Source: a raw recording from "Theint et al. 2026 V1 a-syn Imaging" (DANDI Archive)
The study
Thy1-jRGECO1a mice were injected in primary visual cortex (V1) with alpha-synuclein pre-formed fibrils, which seed aggregates, or a control solution, then imaged awake through a cranial window over the following months, as a model related to Lewy body dementia.

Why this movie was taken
It is one of many recordings of spontaneous and visually evoked activity; it was not chosen for what it shows. Head-fixed mouse 758, upper layers of V1, 6 months after injection; the file does not say which injection. Two-photon imaging of jRGECO1a, a red calcium indicator that brightens when neurons and their processes fire; aggregates are not reported. Left: fluorescence. Right: same field, dF/F against each pixel's 30th percentile, black 0%, white +74%; faint grain is photon noise. By protocol, gratings in one of 8 directions were shown to the opposite eye for 1 s, with 3 s gray between; onsets and directions are not in the file. The clip is a 59.6 s excerpt, 150 frames 0.4 s apart, each averaging 4 raw frames (10 Hz), so faster changes are blurred. Pixels 1.1 µm. Frames are rigidly aligned, but motion in depth remains; bleaching is uncorrected.

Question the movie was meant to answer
Where and when does fluorescence change in this field during grating presentation, and how do cells differ?

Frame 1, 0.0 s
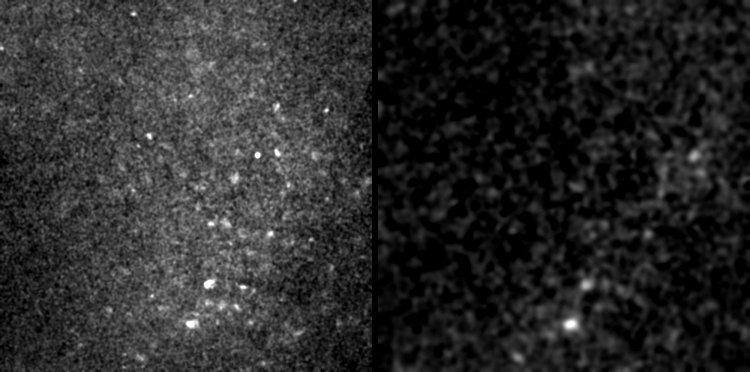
In this field, excitatory neurons in the upper layers of V1 carry jRGECO1a under the Thy1 promoter. Spikes open voltage-gated calcium channels, calcium binds the sensor's calmodulin domain and fluorescence rises, then falls as calcium is pumped out and released from the sensor. In anaesthetised V1 of Thy1-jRGECO1a mice half of the signal is lost in 110 to 180 ms (PMC6181368), less than one frame here. Thalamic and local cortical input make many V1 neurons orientation- or direction-selective, so each grating should recruit only some of them, on top of spontaneous and arousal-linked firing. In other work, alpha-synuclein fibrils seed aggregates that can disturb synapses and excitability, but this mouse's injection is unstated, so its activity cannot be assigned to pathology.

At this moment the network is mostly near baseline, with sparse activity. One compact, roughly soma-sized source low in the field is strongly above its own baseline, a neighbour just above it is moderately raised, and a dim source toward the opposite flank is weakly raised. Brightness alone does not mean firing: a sharp round spot above and to the right of the field centre (the central spot) is among the brightest in fluorescence yet shows no dF/F rise. It may be sensor accumulated in lysosomes, reported in these lines (PMC6181368), or a quiet cell or process. Whether a grating is on is unknown, so these signals could be evoked or spontaneous.

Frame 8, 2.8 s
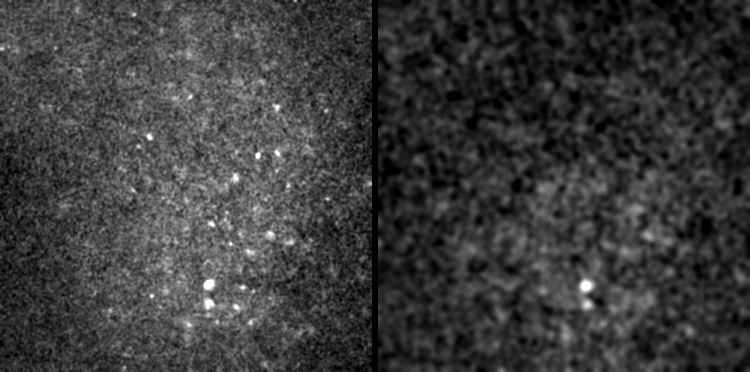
Small, changing subsets of neurons fire in turn, with no sign of the whole population firing together. The low source active at the start stays strong to 0.8 s and is gone by 1.2 s, as expected when firing stops and calcium is cleared. A compact source just below the field centre, probably a soma, jumps to the top of the scale at 0.4 and 0.8 s, dips at 1.2 s, is strong again at 1.6 s and is gone by 2.0 s, suggesting two spike bursts in quick succession. One source to its lower right peaks at 2.0 s; another beside that one rises at 2.0 s, peaks at 2.4 s and is still moderately raised at 2.8 s.

The neighbour moderately raised at 0.0 s falls to baseline, then fires again strongly at 2.8 s. A source directly below it jumps at 2.4 s and is still high. Fixed bright landmarks keep their sharpness throughout, and depth motion would tend to shift many sources together, so it explains these staggered changes poorly. The diffuse lower-central rise at 2.8 s may be neuropil input, but it is weak. The bright central spot stays flat in dF/F, still arguing against firing there. Differing tuning or spontaneous activity could produce this turnover.

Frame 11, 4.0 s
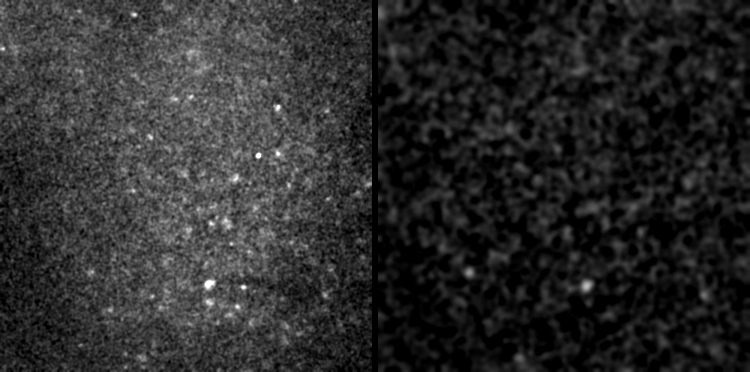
The network passes through a brief field-wide rise in activity and then quiets, while one neuron outlasts it. The diffuse dF/F that was lower-central at 2.8 s covers most of the field at 3.2 s, averaging nearly 18%, weakens by 3.6 s and is near baseline at 4.0 s. Many dendrites and axons taking up calcium together, from a grating or an arousal shift, could produce this neuropil signal. Tissue movement in depth is less likely, because the fixed bright landmarks keep almost the same sharpness. A few compact sources in the upper field and one near the bottom also rise at 3.2 s and are gone by 4.0 s.

The strongly active low neuron drops from its 2.8 s peak but stays moderately raised through 4.0 s, suggesting continued spiking rather than simple decay. The source beneath it nearly vanishes, returns at 3.6 s and fades again, perhaps through separate short bursts. A source to their left is newly raised at 4.0 s, so turnover continues.

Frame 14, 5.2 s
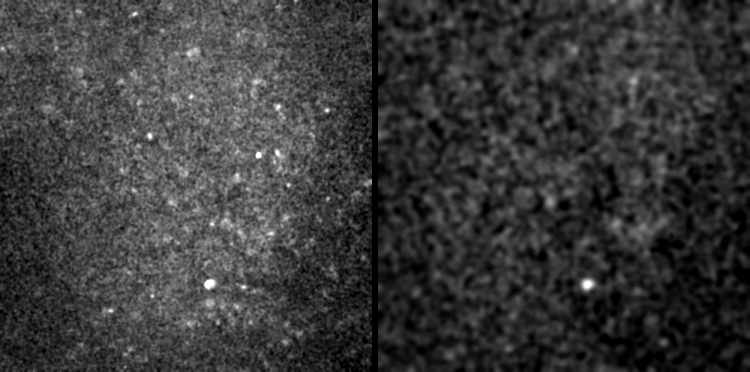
The low neuron fires again rather than winding down: its dF/F jumps at 4.4 s, dips at 4.8 s and is strong again at 5.2 s. Sustained firing with renewed bursts fits this better than passive calcium decay. Its outline is slightly stretched at 4.4 s, so a little movement may add to that peak, but the compact signal at 5.2 s still supports spiking. The source to its left that rose at 4.0 s is already gone by 4.4 s, probably after a brief burst.

A second diffuse neuropil rise builds as patches in the upper right and right of centre at 4.8 s, then spreads over much of the field by 5.2 s. A thin streak in the upper right may be a dendrite or axon taking up calcium. This comes about 2 s after the 3.2 s rise, while grating onsets are 4 s apart, so both are unlikely to be onset responses. Arousal, ongoing cortical activity or depth motion could explain at least one.

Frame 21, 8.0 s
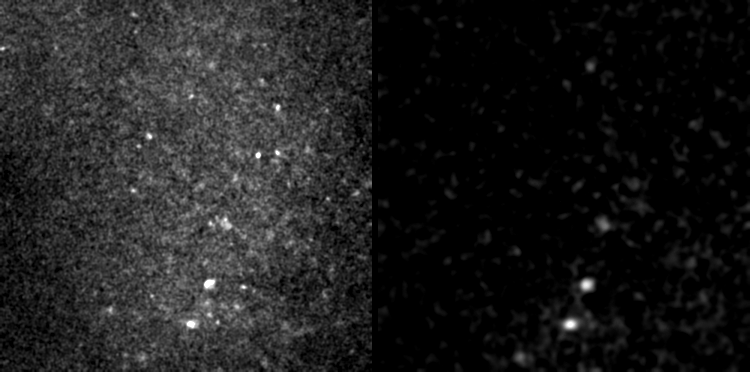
Firing passes from the low neuron to another neuron above it, then returns. The low neuron dims at 5.6 s and sits near baseline from 6.0 to 7.6 s. The neuron above it, the one just below the field centre that burst at 0.4 to 1.6 s, rises sharply at 5.6 s and stays at the top of the scale to 7.2 s. That is many times the sensor's decay, so it kept spiking. It steps down at 7.6 s and is only weakly raised at 8.0 s. A source at the right edge is also strong at 6.4 and 6.8 s, then gone by 7.6 s. The low neuron fires again at 8.0 s, together with a source below and to its left, the one active at 0.0 s. This alternation fits differing tuning or spontaneous bursts, and does not show that one inhibits the other.

Several smaller sources left of centre light up briefly at 5.6 or 6.4 s. Neuropil activity contracts to a diagonal band at 6.0 s, spreads broadly again at 7.2 s, 4 s after the 3.2 s rise, then falls nearly everywhere to baseline or below by 8.0 s. Fixed landmarks lose only about 5% of their contrast, so less synaptic input explains the drop better than depth motion.

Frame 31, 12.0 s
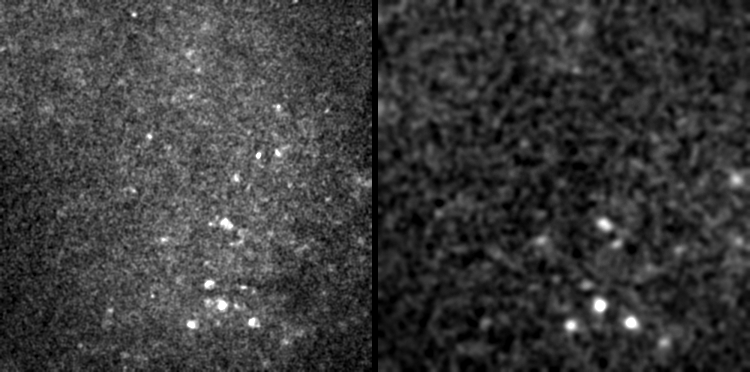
A small group of neurons becomes active almost together after several seconds of sparser firing. By 12.0 s the neuron just below the field centre, the lower-left source, a source just below and to the right of the low neuron and one to that one's lower right are all strongly raised. The last shows no clear rise at 11.2 s, so it probably began a burst in the final 0.8 s. The source below and right lies beside, and is distinct from, the one directly beneath the low neuron that was active at 2.4 s. Weaker sources toward the right flank and left of centre join them. Shared input, perhaps from a grating, could recruit such a subset. The neuropil rises at 3.2 and 7.2 s are 4 s apart, and that at 12.0 s comes 4.8 s later; those at 5.2, 8.8 and 10.4 s fit this cycle less well.

Before this, the lower-left source stays raised, strongest at 10.0 to 10.4 s and weakest at 11.6 s. The low neuron fires when the field is dark (8.0 s) and again when it brightens (10.4 s), and is near baseline from 8.8 to 9.6 s, so its switching does not follow the background. Unequal rises across cells at 12.0 s, with fixed landmarks as sharp as before, favour real firing over motion.

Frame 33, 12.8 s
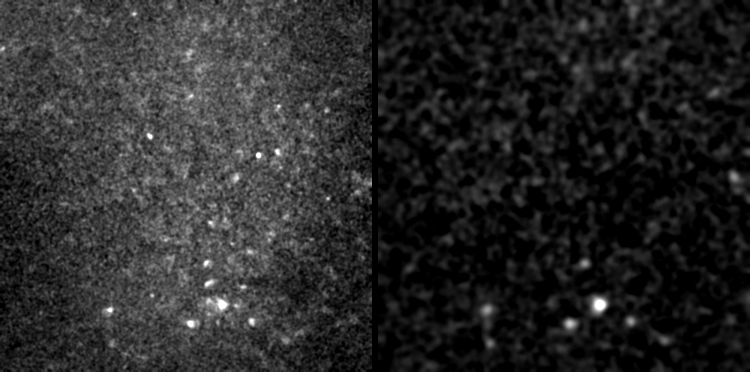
The group that became active together at 12.0 s now breaks up, with its members quieting at different rates. The neuron just below the field centre loses about half of its dF/F by 12.4 s and is at baseline by 12.8 s, so its burst had probably ended. The lower-right source stays strong to 12.4 s, then falls to about half, while the lower-left source dims but remains raised. Only the source just below and to the right of the low neuron stays at the top of the scale throughout, suggesting continued spiking, although saturation hides any partial decay. Differences in firing duration could explain this spread better than one shared input ending.

A source further toward the lower right peaks at 12.4 s and fades, and two weak ones appear toward the lower left at 12.8 s. Neuropil darkens almost everywhere by 12.4 s. Fixed landmarks keep their contrast, so less synaptic input, with calcium cleared within a frame or two, explains this better than depth motion.

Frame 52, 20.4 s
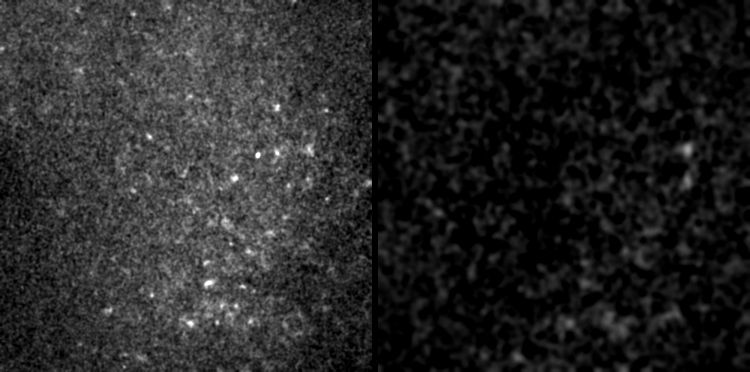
Firing in the 12.8 s group dies down, activity moves to other neurons, and by 20.4 s the network is nearly quiet. The source just below and to the right of the low neuron is only weakly raised by 13.6 s, so its spiking had nearly stopped, but it fires again briefly at 14.4 s. At 15.2 s neuropil rises broadly and a few small sources left of centre brighten. By 16.8 s the neuron just below the field centre fires strongly again, alongside the lower-left source. Its compact signal far exceeds the surrounding neuropil, which favours real spiking.

At 17.6 to 18.0 s the field darkens and several sources from 12.8 s reappear weakly in the same places, including the upper of the two lower-left ones. The landmarks stay sharp, so renewed firing of the same cells is likelier than a returning plane. The strongest event then comes at the right edge, where the source active at 6.4 s peaks at 18.4 s and fades by 19.2 s, with a few weaker neighbours.

Neuropil rises at 15.2 and 18.8 s lie close to the 4 s cycle begun at 3.2 and 7.2 s, which favours a grating contribution, although off-cycle rises such as 16.8 s also occur. Only two weak right-flank sources stand out at 20.4 s.

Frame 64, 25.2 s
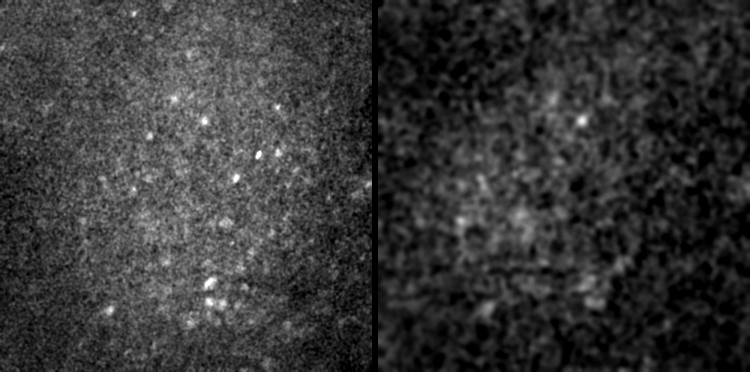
Activity passes among a few neurons, then spreads through the neuropil as the tissue moves. At 21.2 s a source to the upper right of the low neuron is strongly raised, but it is near baseline by 22.0 s, so its burst was probably brief. The low neuron peaks at 22.8 s. The source just below and to its right fires at 23.2 s, dips, and is at the top of the scale at 24.0 and 24.4 s. It stands out at 24.0 s while most of the field is dark and the landmarks are still sharp, which favours local spiking over a shared brightness change. A source far toward the lower left returns several times, strongest at 24.4 s.

Neuropil dF/F rises to about 9% at 22.8 to 23.2 s, on the 4 s cycle with 15.2 and 18.8 s, then fades. It rises again, more strongly left of centre, at 25.2 s as an upper-central source lights up. From 24.4 to 25.2 s the fixed landmarks lose about a tenth of their contrast, the normally round central spot is stretched and several right-flank spots disappear, while a bright spot to its lower left swells and brightens to a peak at 24.8 s. Brain motion therefore probably shifted the imaged plane about 0.8 s before this rise and may account for part of it.

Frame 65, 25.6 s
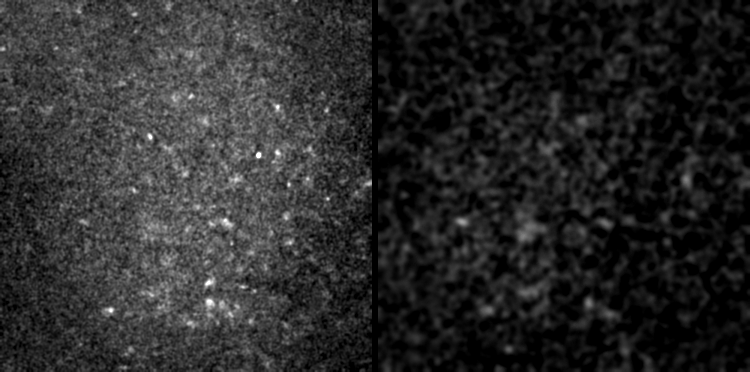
The broad neuropil rise at 25.2 s collapses within 0.4 s, and the upper-central source falls from strongly to barely raised. A brief burst followed by calcium clearance could do this, since this line's sensor loses half its signal in 110 to 180 ms in other work (PMC6181368), so the speed alone does not point to motion. The anatomy does. Over the same step the stretched central spot becomes round again, several small right-flank spots reappear and the fixed landmarks regain their usual contrast, while a bright spot to its lower left dims. The imaged plane has therefore probably shifted back, so brain motion likely explains much of the 25.2 s rise, and that upper-central signal is weak evidence of spiking.

A small source on the left and a diffuse patch left of centre stay weakly raised in nearly the same places. Local calcium activity may persist there, although decay of an earlier signal is also possible. Otherwise the network is close to baseline.

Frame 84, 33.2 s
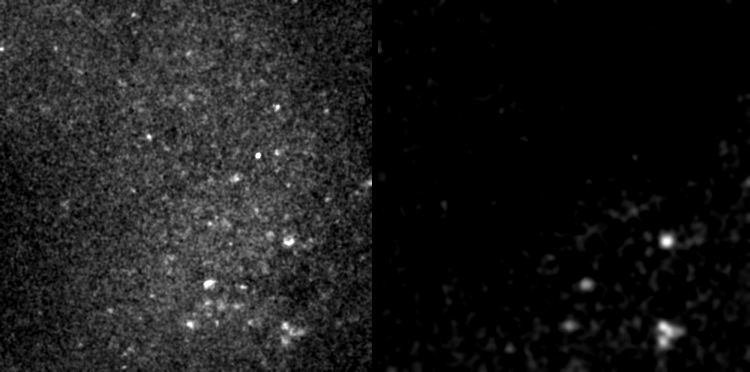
Firing moves between small groups of neurons low in the field, with near-quiet stretches between. By 28.0 s the lower-left source and the one just below and to the right of the low neuron, which also fired together at 12.0 s, are strongly raised, with the low neuron weakly so; all are near baseline by 29.6 s. At 32.0 s a neuron low toward the right fires strongly while the field is not unusually dark, which favours real spiking, and the right-edge source joins it at the top of the scale at 32.4 s. At 33.2 s the low right signal has spread into several lobes, perhaps neighbouring cells or processes joining in. A right-flank neuron is now strongly raised too, its partly ring-like fluorescence fitting cytosolic sensor around a nucleus.

At 28.0 and 33.2 s the upper and left neuropil falls below baseline. The fixed landmarks keep their contrast even there, so a pause in synaptic input explains these dark fields better than tissue moving or tilting in depth, although small tilts cannot be excluded. The strongest cells differ between the two, so differing tuning or spontaneous bursts are the likelier reason for which cells fire.

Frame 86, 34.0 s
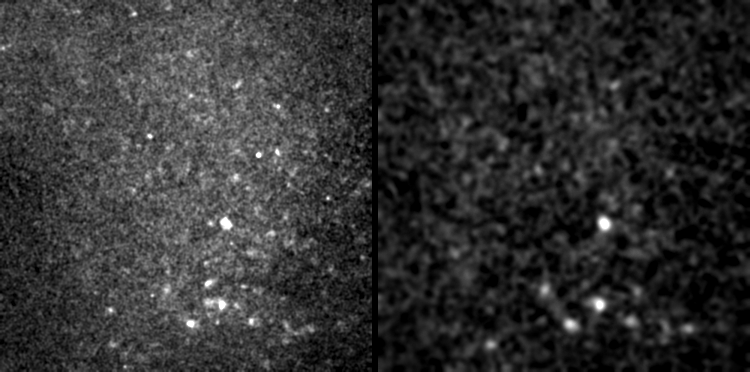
Firing passes from the right side of the active group to neurons nearer the middle, as neuropil activity recovers. By 33.6 s, the lower-left source and the one just below and to the right of the low neuron are strongly raised, and both stay so at 34.0 s. This pair also fired together at 12.0 and 28.0 s, so the two may share input or tuning. The neuron just below the field centre shows no clear rise at 33.6 s, then reaches the top of the scale by 34.0 s. This abrupt, compact signal far exceeds the surrounding neuropil, so a spike burst is likely.

The right-flank neuron and the lower-right cluster dim in steps and are near baseline by 34.0 s, as expected when firing ends and calcium is cleared. Neuropil recovers first toward the lower right, then across the field. A spreading front of activity or a small tilt could produce that order. The fixed landmarks stay sharp in most of the field, so a change of imaged plane has little support.

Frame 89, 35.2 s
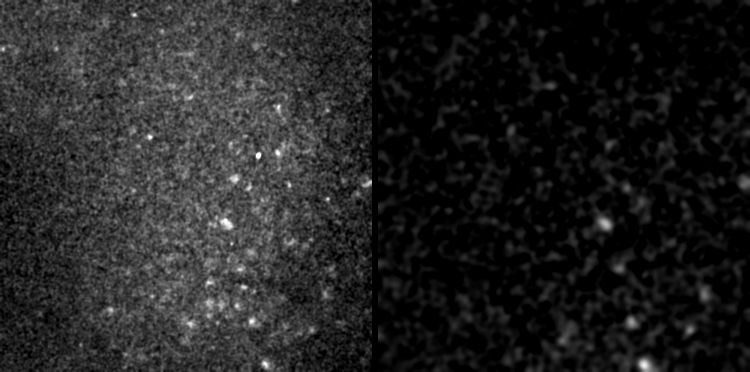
The neuron just below the field centre winds down its firing, while most of its companions quiet sooner. Its dF/F stays at the top of the scale through 34.4 s, then falls stepwise to about 60% at 34.8 s and 49% at 35.2 s. Calcium clearance alone would be faster, because in Thy1-jRGECO1a V1 half of the signal is lost in 110 to 180 ms (PMC6181368). Spiking therefore probably tapered off over this second rather than stopping at once, although saturation hides when the decline began.

The source just below and to the right of the low neuron fades over about 0.8 s, also suggesting a few late spikes. The lower-left source instead loses most of its dF/F within 0.4 s, which matches an abrupt stop and the sensor's own decay. Neuropil darkens too, most strongly in the upper field by 34.8 s, while the fixed landmarks stay sharp, so reduced synaptic input is the likelier cause.

A source at the bottom edge appears at 34.4 s, drops to about half at 34.8 s and is strong at 35.2 s. Two short bursts fit this, although it is cut by the border.

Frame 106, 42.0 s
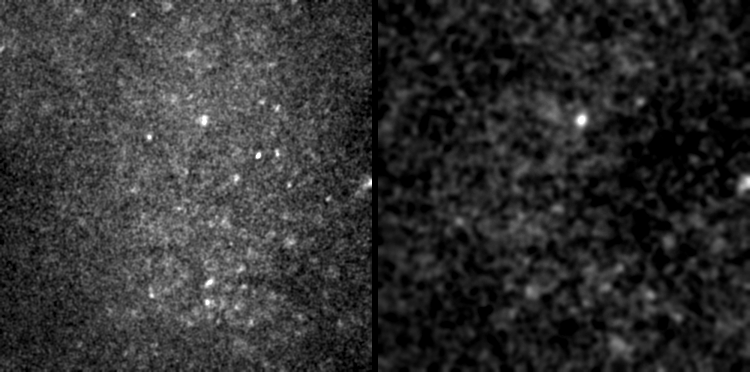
Firing passes from the low neuron to a lower-right neuron and then an upper-central one, with near-quiet between. By 36.4 s the low neuron is at the top of the scale, but it has lost most of its dF/F by 37.2 s, as expected if a burst ended and calcium was cleared. The field is dark at 36.4 s, but so large and isolated a signal favours spiking. At 40.0 s the lower-right neuron that fired at 32.0 s bursts alone in an otherwise dark field, and is down to 30% by 40.4 s. The low neuron returns more weakly at 40.8 s, with the sources beneath it.

A faint neuropil rise at 39.2 to 39.6 s lies on the 4 s cycle; the stronger one at 42.0 s, mostly left of centre, comes early for it, so ongoing input, arousal or motion may contribute. The upper-central source, near baseline at 41.2 s, is now strongly raised. From 41.2 s the fixed landmarks have lost about a tenth of their contrast, much as at 25.2 s when this source last lit up. A shifted plane may therefore be revealing this cell, and its spiking is uncertain. The right-edge source also brightens, as at 18.4 and 32.4 s.

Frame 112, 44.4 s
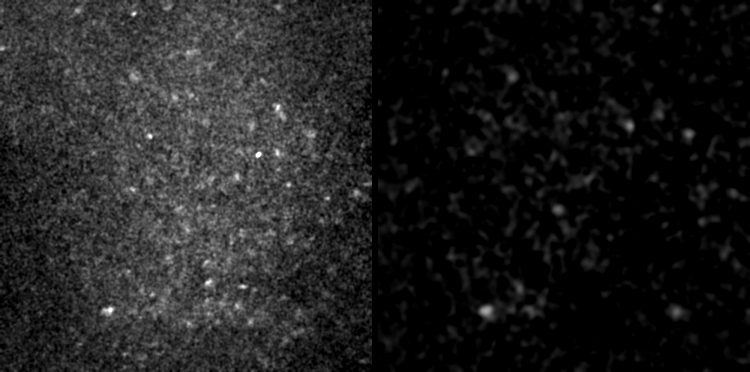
The upper-central neuron signals twice while the imaged plane is displaced, then the network quiets. Its first signal falls from 73% at 42.0 s to 18% at 42.8 s; it is back at 71% at 43.2 s and falls to 29% at 44.0 s and baseline by 44.4 s. The two rises and falls are alike, and fit two short bursts. The fixed landmarks, however, stay 5 to 15% below their usual contrast until 44.0 s, and the central spot is stretched at 43.6 s, so tissue passing through the plane could also make this cell come and go.

Three sources toward the lower right are raised at 42.4 s and mostly gone by 43.2 s. Just below the field centre, an elongated source rises at 42.8 s, then gives way to small lobes and diffuse neuropil signal that fade by 44.0 s. A process and its neighbours could be taking up calcium, or the plane could be shifting. The broad neuropil rise lasts from 41.6 to 43.6 s and peaks at 43.2 s, on the 4 s cycle.

Neuropil then falls across the field. A far lower-left source rises sharply at 44.0 s and persists at 44.4 s as the landmarks recover, so local spiking is likely there.

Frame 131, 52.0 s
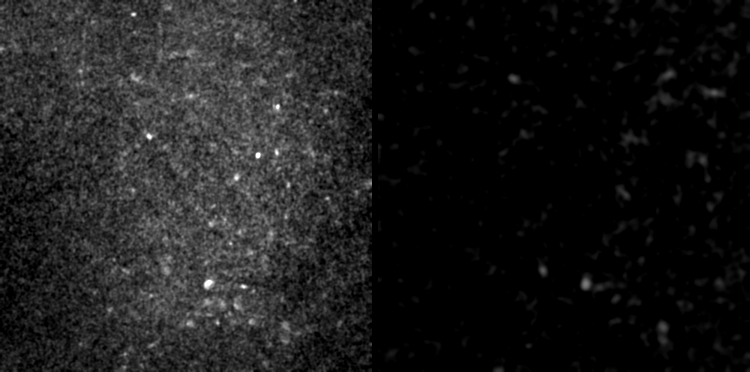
V1 activity stays sparse and keeps moving between cells, interrupted by two neuropil rises. The far lower-left source reaches the top of the scale at 44.8 s, is moderately raised at 45.6 s and at baseline by 46.8 s. It outlasts a single calcium transient, so sustained firing is likely. Two sources near the right flank fire together at 46.4 s. At 49.2 s the right-flank neuron that fired at 33.2 s and a source below and beyond it are moderately raised, and both are gone by 50.8 s, as expected of brief bursts.

Neuropil dF/F rises over most of the field at 47.6 s, collapses below baseline by 48.0 s, then rises again at 50.8 to 51.2 s. With the 43.2 s rise, this spacing is close to the 4 s grating cycle. The landmarks keep their usual contrast in both rises, so shared, probably grating-driven, synaptic input is the best reading, with arousal not excluded.

By 52.0 s neuropil is again below baseline nearly everywhere. The low neuron, which rose at 51.2 s while the neuropil was still up, is fading and only weakly raised, so its signal did not depend on the dark field.

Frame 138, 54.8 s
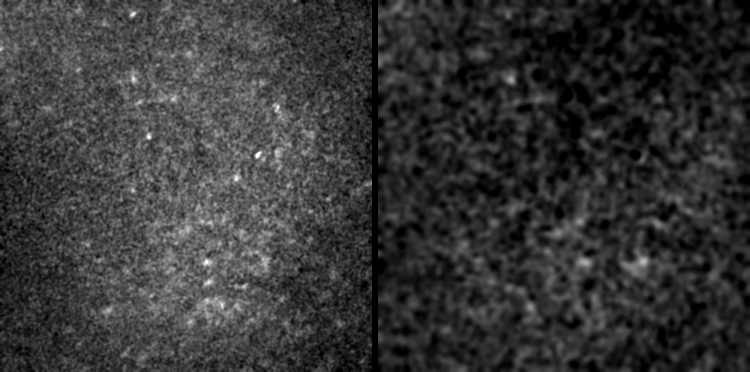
Firing moves through a few lower-field neurons, then a probable tissue shift coincides with the next neuropil rise. By 52.8 s two compact sources toward the lower right are moderately raised, and both fade by 53.6 s. A third, just beneath the one nearer the edge, peaks at 53.6 s and declines, so neighbouring cells probably took turns. A source just above the low neuron rises at 54.0 s and reaches the top of the scale at 54.4 s. The central spot stays round and neuropil low, which favours spiking. A right-flank source strengthens alongside it.

By 54.8 s neuropil dF/F rises almost everywhere and these two sources lose about 40% of their signal, a decline that calcium clearance alone can explain. The central spot is stretched and the fixed landmarks lose about a tenth of their contrast, as at 25.2 s, so brain motion contributes. The rise also comes about 4 s after that at 50.8 to 51.2 s, so grating-driven input probably contributes too.

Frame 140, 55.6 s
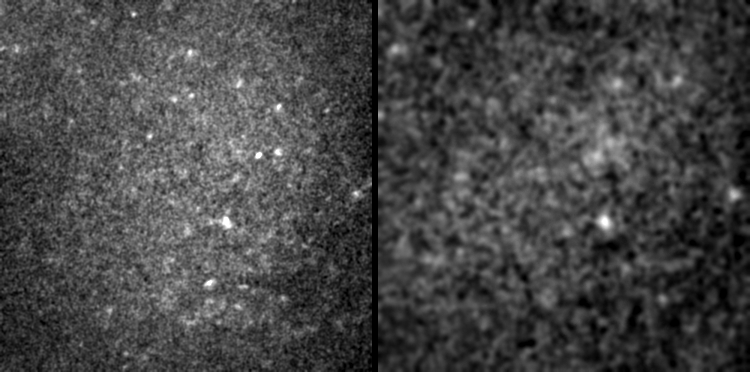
The neuron just below the field centre probably fires again as a broad neuropil rise peaks. Its compact dF/F shows no clear rise at 55.2 s and nears the top of the scale by 55.6 s, far above the surrounding neuropil. A diffuse patch to its lower left is moderately raised at 55.2 s and has lost its distinct signal by 55.6 s, so local processes may have taken up calcium first, though the plane is still moving.

Neuropil dF/F reaches about 17% on average, and its strongest part shifts from the lower field to the centre and upper field. The central spot is rounder again and an upper-left source has faded, but the fixed landmarks are still below their usual contrast, so tissue displacement probably contributes. The rise has lasted since 54.8 s and comes about 4.4 s after that at 51.2 s. It therefore falls at the same phase of the 4 s cycle as the rises at 43.2, 47.6 and 51.2 s, which favours a grating response with motion added.

